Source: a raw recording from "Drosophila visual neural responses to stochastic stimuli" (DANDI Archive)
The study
The authors altered ion channel expression in single cell types of the Drosophila motion-detection circuit and asked how the timing of inputs to the direction-selective T4 (light edges) and T5 (dark edges) cells relates to speed tuning.

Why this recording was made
It is one of many; by its label it is a genetic control, a female with the Mi1 driver and no manipulation. T4 and T5 in the optic lobe of a living fly express GCaMP6f (brighter when calcium rises), imaged by two-photon at 930 nm. Left: fluorescence, fixed contrast. Right: change from baseline (dF/F against each pixel's 25th percentile; black -100%, white +481.9%). The session included sine-wave gratings, but the stimuli and their times in this clip are not stored. Raw frames 1-780 of 12762, 4 averaged per frame, 195 frames, 0 to 59.69 s at the stated 13 Hz (a series header says 3 Hz, taken as an error). 1 px smoothing, enlarged 2x; scale not recorded; may be rotated or mirrored. The stored frames appear already motion-corrected; 197 raw frames were shifted over 8 px, so black margins and jumps can be artefacts. Horizontal stripes or uniform flicker are probably stray stimulus light. Bleaching is uncorrected. The clip was not chosen for its content.

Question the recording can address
Does the calcium signal in these neurons change during this minute, and if so where and when?

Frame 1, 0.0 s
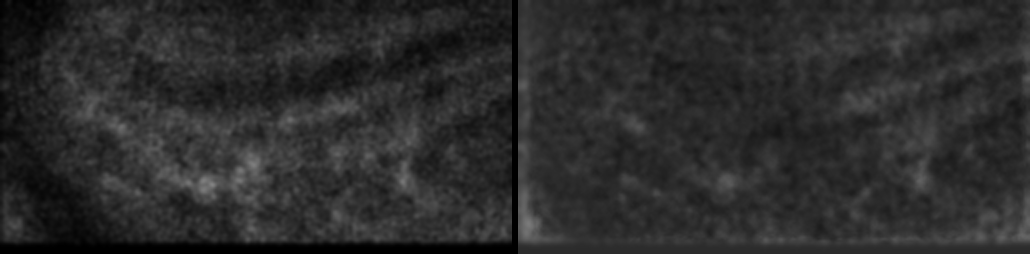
T4 and T5 cells are the first strongly direction-selective neurons in the fly's motion pathway, and here they are close to rest. From other work, each T4 dendrite in the medulla compares signals from neighbouring points in space that arrive with different delays. Mi1 is one of its main excitatory inputs for light edges, while T5 does the same for dark edges in the lobula using other inputs. Both send axons to the lobula plate, where four layers each carry one preferred direction. When motion suits a cell, it depolarises, calcium enters through voltage-gated channels, and GCaMP6f brightens. The wider study changes channels in input cells to shift this timing; this fly has the Mi1 driver but no manipulation, so its Mi1 cells should deliver normally timed signals.

GCaMP6f fills curved, roughly parallel bands of neuropil separated by a darker strip, probably layers of T4/T5 processes, though I can't assign them to specific layers or separate T4 from T5. Most of this tissue sits near its own baseline. A few small patches along the lower band and in the close-up are modestly brighter, perhaps terminals with slightly raised calcium, but noise or small residual motion could give the same in one frame.

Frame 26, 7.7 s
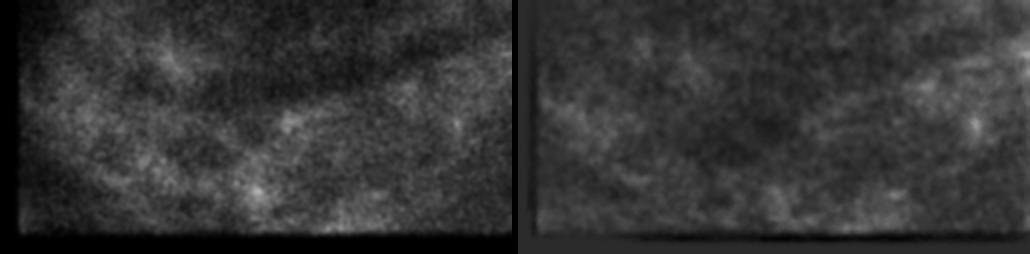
Small groups of T4/T5 processes probably raise their calcium at different moments, while most of the neuropil stays near baseline. One patch, in the band across the dark strip from the main neuropil, is bright by 3.7 s, still visible at 6.5 s and weaker by 7.7 s. Another, in the lower band, is dim at 5.2 s, strongest at 6.5-6.8 s and mostly faded by 7.7 s. Each lights up without the whole tissue brightening, which argues against stray light. Because T4/T5 arbors map visual space, local motion reaching different columns could drive such separate transients, with fluorescence falling as calcium is cleared; without stimulus times this is a guess.

Movement is the main alternative, but it looks fast and rhythmic rather than a lasting shift. Thin branching neurites are crisp at 1.2 s, soft at 3.7 s and partly back by 4.9 s, and fine texture sharpens and softens in roughly alternate frames, so the brain probably rocks through the focal plane. Both patches stay raised through several such cycles, which a single focus crossing would not produce. The small bright patches at 0 s may still be structures in focus rather than raised calcium.

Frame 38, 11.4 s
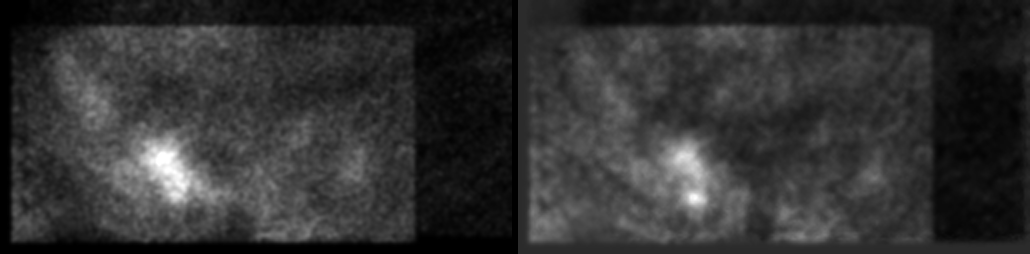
Parts of the T4/T5 arbor probably gain calcium from about 8 s, on top of continued rocking through focus. From 7.7 to 8.3 s the processes bordering the dark strip brighten, and long, thin layers stand out together before softening by 8.9 s. By 9.5 s a rounded dark area with a thin bright rim appears, perhaps a gap or tract between neurites, with a compact bright cluster beside it through 10.2 s. Calcium alone would not redraw the anatomy like this, so depth is changing. But four other genetic-control flies from this dataset also brighten between about 8 and 10 s, so a shared visual event, perhaps the stimulus appearing, probably contributes.

Activity then appears at the arbor's outer end. A patch there is bright at 10.8 s, when the cluster beside the dark area is weak. By 11.1 s the signal stretches from one to the other, and by 11.4 s it is strongest in the cluster, while most surrounding neuropil stays dim. This order suggests a signal travelling inward, as an edge crossing neighbouring retinotopic columns could produce.

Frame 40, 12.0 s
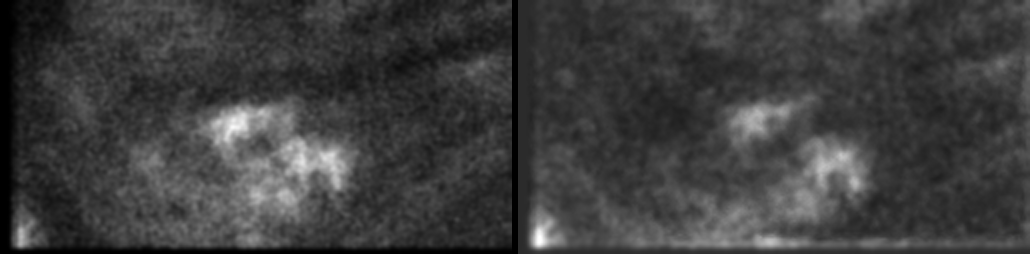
A raised signal probably moves on through the T4/T5 processes, away from the arbor's outer end, as expected if neighbouring columns gain and then clear calcium in turn. At 11.4 s it is one compact oblique cluster. By 12.0 s that site has dimmed, and two bright patches flank a darker gap farther along. Halfway between, at 11.7 s, old and new sites are both visible at reduced brightness, as expected when one averaged frame spans the change. The surrounding tissue moves only about a tenth as far as the signal, so most of this step is not an alignment error.

The change of shape, from one cluster to separated patches, may mean that terminals in two layers are active, though depth motion could also bring neighbouring branches into focus. Movement of this one brain cannot be the whole cause, because four other control flies show activity at the same time, mostly advancing in the same sense. A visual stimulus shared by all of them can explain that.

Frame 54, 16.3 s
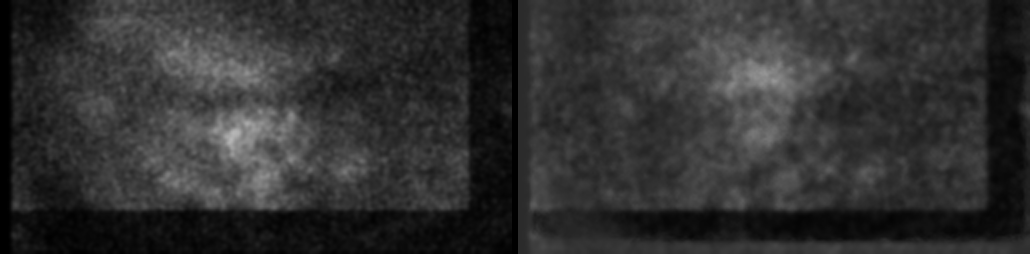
The raised signal completes its passage along the T4/T5 band, probably as successive columns gain and clear calcium. At 12.6 s one patch sits beside the dark strip while the other is compact and intense farther along. The second patch keeps advancing at 12.9 and 13.2 s and reaches the arbor's far end by 13.5 s, where it fades over the next second or so. The whole crossing from the outer end takes about 2.7 s. Alignment shifts strongly at 12.9-13.8 s, but the branching group left beside the strip keeps nearly the same position, so the patch moves relative to the tissue. Other control flies show the passage at this time too, and in them background light from the screen has risen. A light edge driving mainly T4 is therefore plausible, though still a guess.

From 15.1 to 15.7 s the branching group beside the dark strip brightens into a beaded cluster while most neighbouring neuropil stays dim, consistent with calcium rising in a few terminals. Fine processes still change around it, however, so depth motion remains possible. At 16.3 s it gives way to diffuse bands as the field shifts again; that loss cannot be read as calcium clearance.

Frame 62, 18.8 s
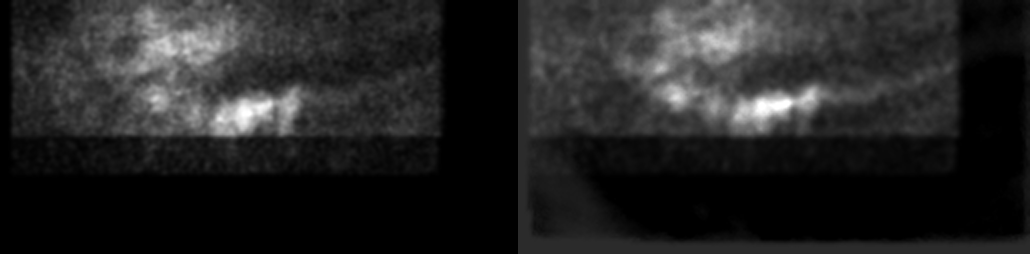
A group of T4/T5 processes beside the dark strip probably persists through this interval, while brain movement changes how clearly it is seen. From 16.6 to 18.5 s it stays in nearly the same tissue position as a short arch, which fits a stable, densely labelled bundle or row of terminals better than a travelling calcium signal.

The best candidate for local calcium entry is a small spot just beyond the arch. While alignment is steady, it brightens from 17.2 to 17.8 s and is weaker by 18.5 s. A thin stalk below the arch sharpens at 17.5 s and then fades as the spot peaks, so focus is also changing.

At 18.5 s a patch across the strip brightens, and by 18.8 s both it and the arch are intense. Calcium could contribute, but a thin process sharpens alongside them during a very large alignment shift, so this strong dF/F peak probably reflects movement at least in part.

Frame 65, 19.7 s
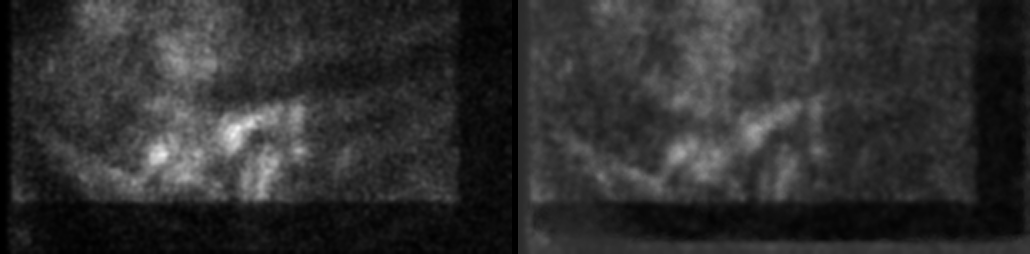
The T4/T5 arbor is probably still moving through focus, so these changes do not show a clear calcium burst ending. From 18.8 to 19.1 s the arch beside the dark strip dims as the thin process trailing from it fades too. By 19.4 s the arch is a soft band, and the separate bright patch beside it is lost; frames averaged at different alignments lower the signal further.

By 19.7 s the arch is sharp again, with branch-like processes below it that were largely outside the field at the large shift. Their appearance therefore gives no evidence of calcium entry. A compact spot lies lower relative to the arch than the earlier patch did, so it may be a different terminal or branch.

The arch is almost as bright in fluorescence as at 18.8 s, yet its dF/F is much lower. That mismatch suggests the earlier dF/F peak was inflated by displaced tissue meeting another location's baseline.

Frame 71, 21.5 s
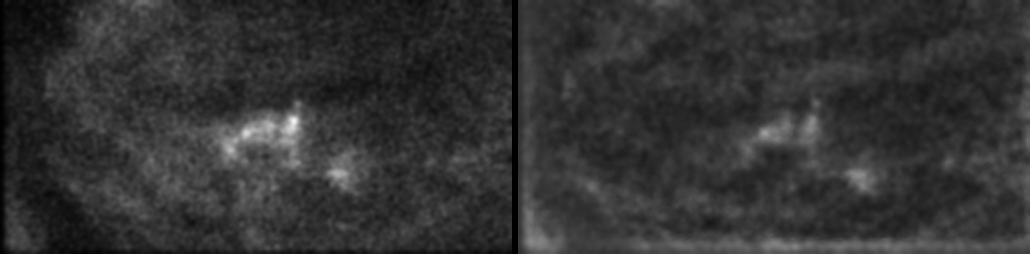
The T4/T5 processes in the arch and in a small spot just beyond it stay bright while their neighbours fade, which probably mixes a change of depth with, perhaps, local calcium entry. Fast movement still dominates at first: arch, stalk and side patches are sharp at 20.3 s, merge into diffuse patches at 20.6 s, and return in nearly the same places by 20.9 s. Calcium cannot blur and restore fine anatomy like that, so the arch is probably a stable bundle or row of terminals.

From 20.9 to 21.5 s the tissue holds steadier. The cluster on the far side of the arch from the spot, and the stalk below, fade together, suggesting that the plane has moved off them. The spot is most compact at 21.2 s, then loosens slightly, while the arch becomes brighter and beaded by 21.5 s in both fluorescence and dF/F. Opposite changes in neighbours argue against stray light or bleaching. Calcium rising in arch terminals is possible, but branches coming into focus would look the same.

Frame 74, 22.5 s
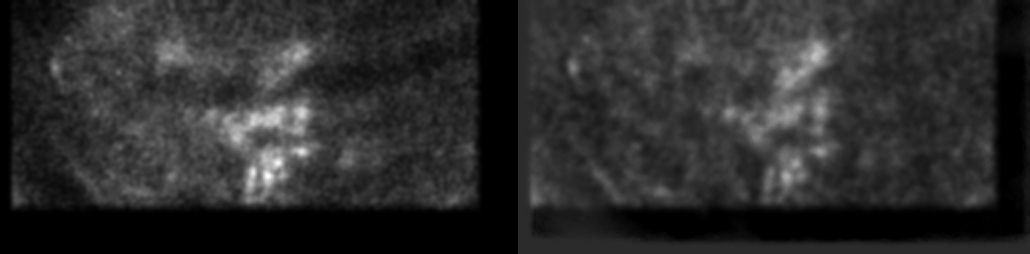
The brain has probably shifted again, bringing a different depth of the T4/T5 arbor into view; a burst of calcium entry is not needed to explain most of this. At 21.8 s the arch's dF/F leaps along its border with the dark strip, yet its fluorescence rises much less. A fainter dF/F line continues along the same border, as expected if labelled tissue slid over the strip's low baseline.

By 22.2 s the fine structure has blurred during a growing alignment shift. At 22.5 s the arch returns sharp in nearly the same tissue position, now with a beaded stalk below it and an oblique process across the strip, while the spot beyond it has almost vanished.

Spot and stalk have now traded places repeatedly, which suggests they lie at different depths. I therefore overrated the spot's brightening near 17.8 s as a calcium candidate. A local calcium contribution remains possible, but can't be separated here.

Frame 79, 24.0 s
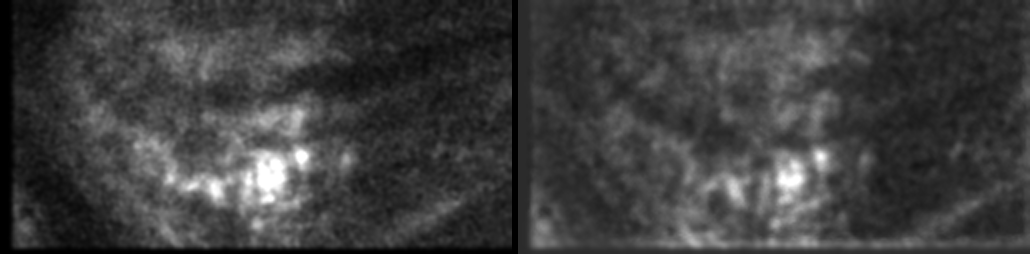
A bright zone sweeps through the T4/T5 arbor along the curved lower band, and neighbouring columns raising calcium in turn is its likeliest cause. After fine structure blurs at 22.8 s, the band's outer end brightens at 23.1 s. The bright zone lies farther along at 23.4 s, reaches the patches below the arch at 23.7 s, and by 24.0 s is strongest in a compact cluster where the stalk was. Sites behind it dim in turn, while the arch stays in nearly the same tissue position but becomes fainter. The path and direction resemble the passage at 10.8-13.5 s.

Four other control flies also become active at this time, with most showing a passage in the same sense. An edge crossing retinotopic columns explains that better than one brain tilting through focus. Background screen light in those flies falls around now, whereas it rose around the first passage. A dark edge, driving mainly T5, is therefore possible. Depth does change as well: a thin process along the dark strip sharpens at 23.1 s and is lost by 23.7 s, so the brightness of any single site is not calcium alone.

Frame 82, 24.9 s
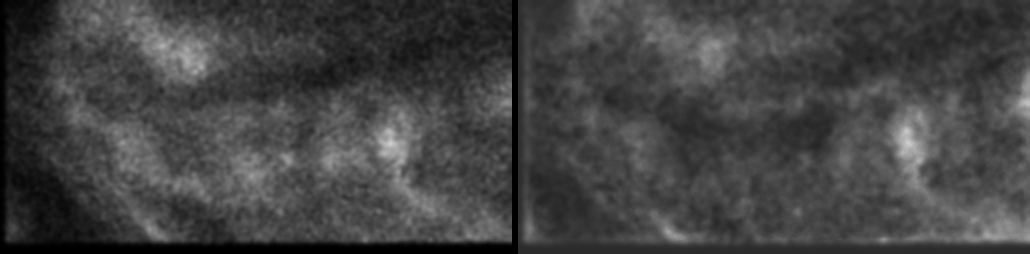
The bright zone keeps travelling through the T4/T5 arbor along the lower band, in the same direction as before, as expected if an edge activates successive columns. The compact cluster at 24.0 s dims into diffuse patches by 24.3 s, with dF/F strongest at their leading side. By 24.6 s a site farther along is brightest, and a process along the dark strip's border lights up beside it. At the original cluster, fluorescence persists but dF/F is low, so the whole pattern has not simply slid sideways. The dark strip also stays in roughly the same place.

Calcium probably rises ahead and clears behind, perhaps in more than one layer, and the shared timing with other control flies still holds as the zone nears the far end. Focus changes remain superimposed: fine texture blurs at 24.3 s and returns at 24.6 s, and by 24.9 s the leading site has become a softer patch trailing an oblique, neurite-like process. These changes affect the zone's sharpness more than its order.

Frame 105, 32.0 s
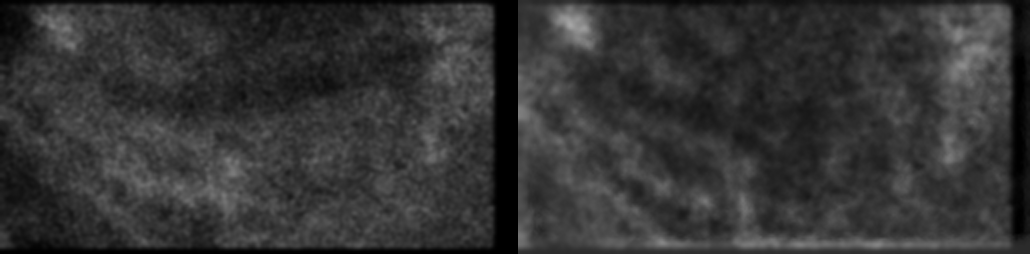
T4/T5 processes across the dark strip and a cluster in the lower band hold strong signal for one to several seconds, so sustained local calcium entry is possible, though movement still confounds it. The patch across the strip is bright at 24.9 s, strengthens by 25.8 s and stays intense through 27.4 s, while the arch site below the strip remains dim. The lower-band cluster is only faintly bright at 26.2 s and intense by 27.4 s. It stays bright at 28.3 s, as fine neurites blur, and at 29.5 s, when layered processes sharpen, while the patch across the strip fades. Persistence through both states makes a brief focus crossing less likely, but a large alignment change preceded the cluster's rise.

The travelling zone reaches the arbor's far end at about 25.5 s, leaving a faint, curved process behind it. The later clusters have no clear counterpart in four other control flies, so they are probably not driven by the stimulus those flies shared.

By 30.8 s the cluster breaks into weak patches, and at 32.0 s most of the arbor is dim and blurred during another shift. Calcium clearance and loss of focus can't be separated here.

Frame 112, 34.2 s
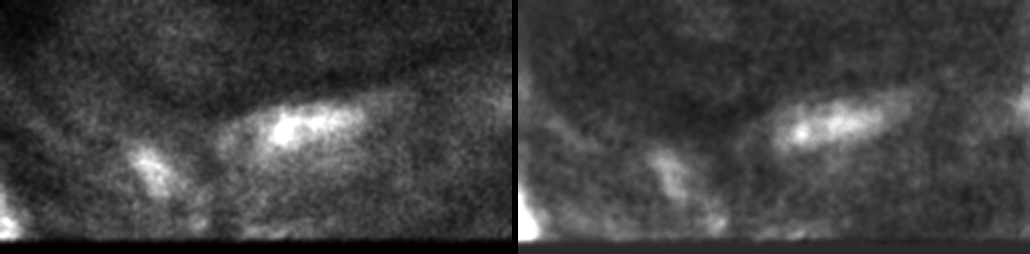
A strong signal travels along one layer of T4/T5 processes at the dark strip's border, probably as neighbouring columns raise calcium in turn. It starts at the layer's far end at 32.3 s, splits into two compact patches farther along by 33.2 s, and reaches mid-layer by 34.2 s, while the first sites fade. The strip stays nearly in place, and the path is far longer than the visible change in alignment, so registration alone does not explain it. Fluorescence and dF/F rise together.

This passage runs opposite to those at 10.8-13.5 and 23.1-25.5 s, which were strongest deeper in the neuropil, in the lower band. In other work, T4/T5 axons preferring opposite directions end in different lobula plate layers (PMC5582866), so reversed motion of an edge could produce both the new direction and the new layer. Four other control flies show the same reversal at this time, which argues strongly against a tilted layer merely crossing focus.

Focus still fluctuates: processes blur at 33.5 s and sharpen at 33.8 s. At 34.2 s a lower-band cluster also becomes compact and bright, which may be focus, calcium or both.

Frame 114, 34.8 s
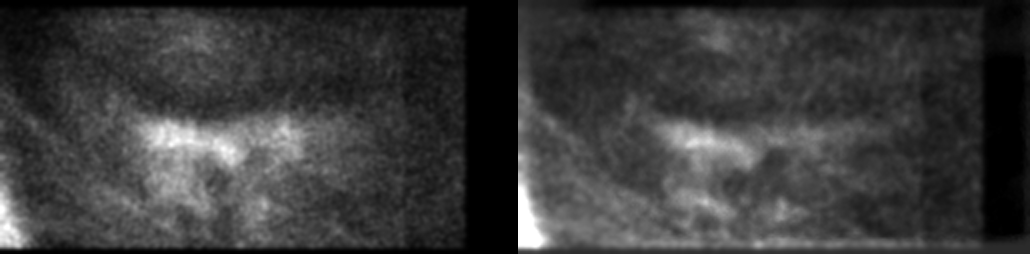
The signal along the T4/T5 layer at the dark strip's border keeps travelling in the same direction, so neighbouring columns may be raising calcium in turn. At 34.5 s two compact patches, joined in an arch over a dark gap, are intense; the leading one was only faint at 34.2 s. By 34.8 s the strongest signal lies farther along, while mid-layer fluorescence and dF/F have dropped. The leading edge advances farther than the alignment changes, which supports the idea of local calcium rising ahead and clearing behind, as a moving edge or grating bar could produce.

Depth also changes, however. Fine layered neurites sharpen at 34.5 s and blur at 34.8 s, and the layer's border turns from slanting to sagging, so a different section of the arbor is probably in focus. The lower-band cluster breaks into beads and then a diffuse glow, making focus likelier than calcium for its brief peak.

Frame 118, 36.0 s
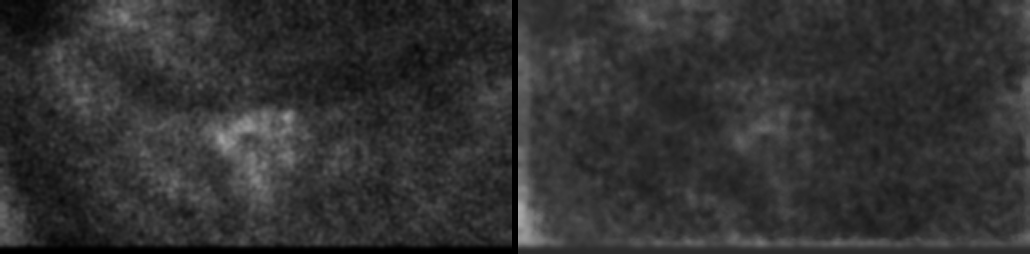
The signal along the T4/T5 border layer probably finishes its passage here, and calcium clearing from the terminals explains part of the loss. At 35.1 s the layer sharpens into beads. Its brightest dF/F lies at a leading bead beyond the 34.8 s front, while the arch behind stays bright in fluorescence but weak in dF/F, so the travel continues in the same direction. By 35.4 s the whole arbor is softer and dimmer, with the strongest remaining signal near the outer end, about 3 s after the passage began at the far end.

The useful comparison is 35.7 s, when the arch and stalk sharpen in nearly their 35.1 s form, yet the layer ahead stays dim in both measures. Blur alone can't explain that. A fall within about half a second suits calcium clearance and GCaMP6f decay after a passing edge, and other control flies end their passages at about the same time.

Alignment still jumps sharply, and an oblique neurite near the leading end, crisp at 35.1 s, is lost, so tilt may add to the loss there. At 36.0 s the arch remains faintly visible with little dF/F, probably a near-baseline, densely labelled structure.

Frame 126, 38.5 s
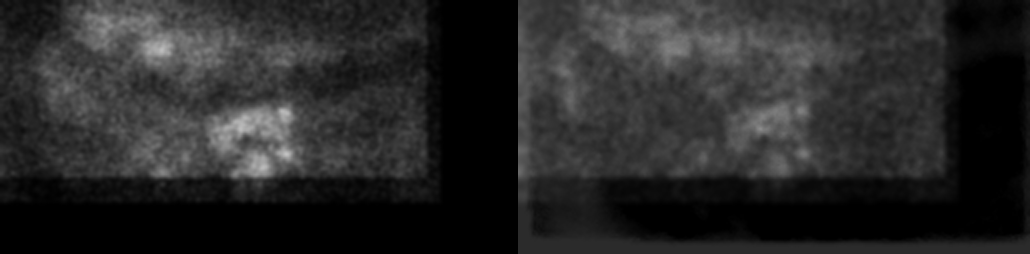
The T4/T5 arch holds a raised signal for over a second without visibly travelling, so sustained calcium in its terminals is possible. Between 36.0 and 36.3 s its fluorescence and dF/F rise together while the alignment looks steady and most surrounding neuropil stays dim, then remain raised through 37.5 s. A near-baseline bundle, as I described it at 36.0 s, would need a focus change to do this, and one is visible: the broad stalk thins as the arch sharpens.

Depth keeps changing afterwards. The patch across the strip strengthens in dF/F at 36.9 and 37.5 s, when the arch is softer, and weakens at 37.2 s, when the arch and an oblique neurite are crisp. That alternation suits tissue rocking through focus better than repeated calcium bursts.

By 38.2 s the arch is starting to close into a ring as its dF/F falls. At 38.5 s the ring is beaded and a patch across the strip is bright, but a very large alignment shift makes a different section of the arbor likelier than new activity.

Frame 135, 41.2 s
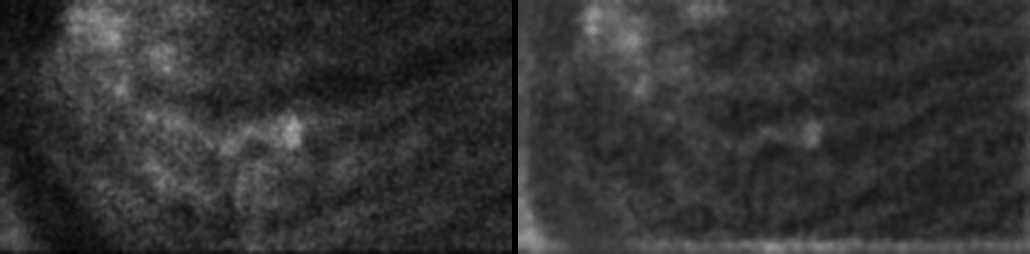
A raised signal probably passes through the T4/T5 layer across the dark strip from the arch, toward that layer's outer end. At 38.8 s both the arch and the part of the layer facing it are intense. By 39.4 s the signal is broad on both sides of the strip, by 40.0 and 40.3 s it is strongest farther out, and by 41.2 s it is mostly in the outermost patches. A bead at the arch's end stays in nearly the same place, so sliding of the aligned image can't explain this long path. Fluorescence and dF/F largely agree.

A passing edge is a weaker explanation here than for the earlier passages, because four other control flies show no matching sweep at this time. Large alignment shifts throughout suggest that this fly moved. Tissue tilting through focus, or calcium driven by image motion that the fly itself caused, are both possible guesses.

Depth does change: thin neurites sharpen at 39.4 s, blur by 40.3 s and partly return. At 41.2 s the arch is a sharp, thin process with little dF/F. Blur can't explain its dimming, but calcium clearance or a different section could.

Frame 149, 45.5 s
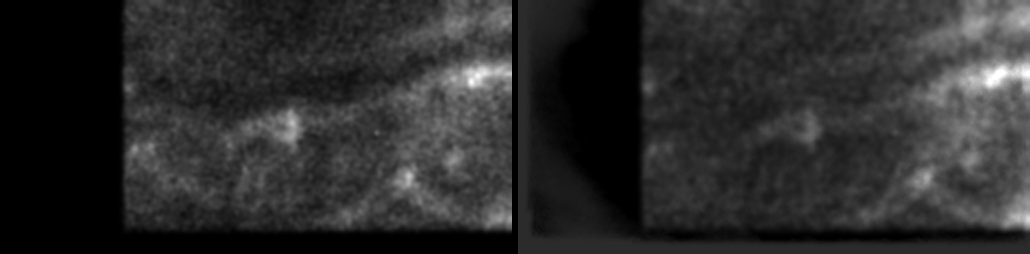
T4/T5 processes at the end of the arbor opposite the earlier outer patches probably gain calcium here, on both sides of the dark strip. That tissue was in the field and dim at 41.2, 43.4 and 44.0 s. It is bright at 44.9 s, and by 45.5 s an intense line follows the strip's border and reaches closer to the arch. The arch keeps its aligned position, so the very large shift at 45.5 s doesn't by itself explain the rise. Fluorescence and dF/F agree, while the arch changes little, which also argues against stray light. An edge entering these columns' part of the visual field is the likeliest cause, since other control flies begin a passage at nearly the same time. A change of section may add to it, because oblique branches appear below the line.

The outer patches fade by 41.8 s, yet beads nearer the arch stay bright through 43.4 s, so the earlier passage did not clear neatly outward. The stalk's brief peak at 42.8 s comes with a shift and is probably largely focus. By 44.0 s the whole arbor blurs, leaving calcium clearance unresolved.

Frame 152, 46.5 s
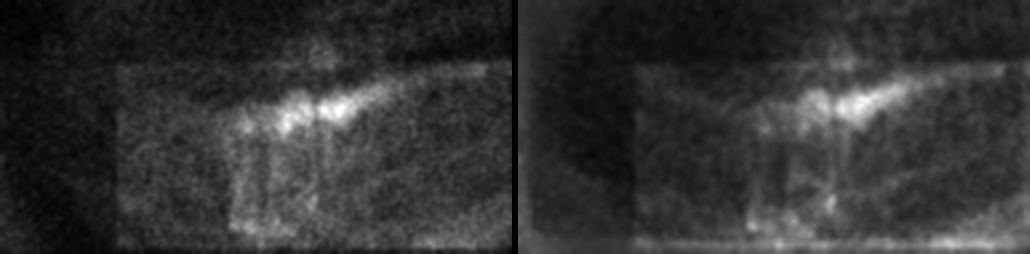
A raised signal travels along the T4/T5 border layer toward the arch, as expected if neighbouring columns gain and then clear calcium in turn. The layer's far end is brightest at 45.5 s. The signal stretches toward the arch by 45.8 s, peaks partway by 46.2 s, and lies beside and within the arch by 46.5 s, as the far end dims. Weaker signals in the lower neuropil and across the strip shift the same way. The direction and layer match the passage at 32.3-35.4 s. Other control flies are also carrying a passage in this sense, so a moving edge is a better explanation than tilt. In those flies screen light falls around this time, as it did at 23-25 s, which would fit a dark edge and mainly T5; that is a guess here.

The arch's own rise is less clear, since it brightens sharply at 45.8 s, before the main zone arrives, then softens at 46.2 s. Thin stalks below it stand out at 46.5 s, where differently aligned frames are averaged, so focus or alignment probably shapes that part.

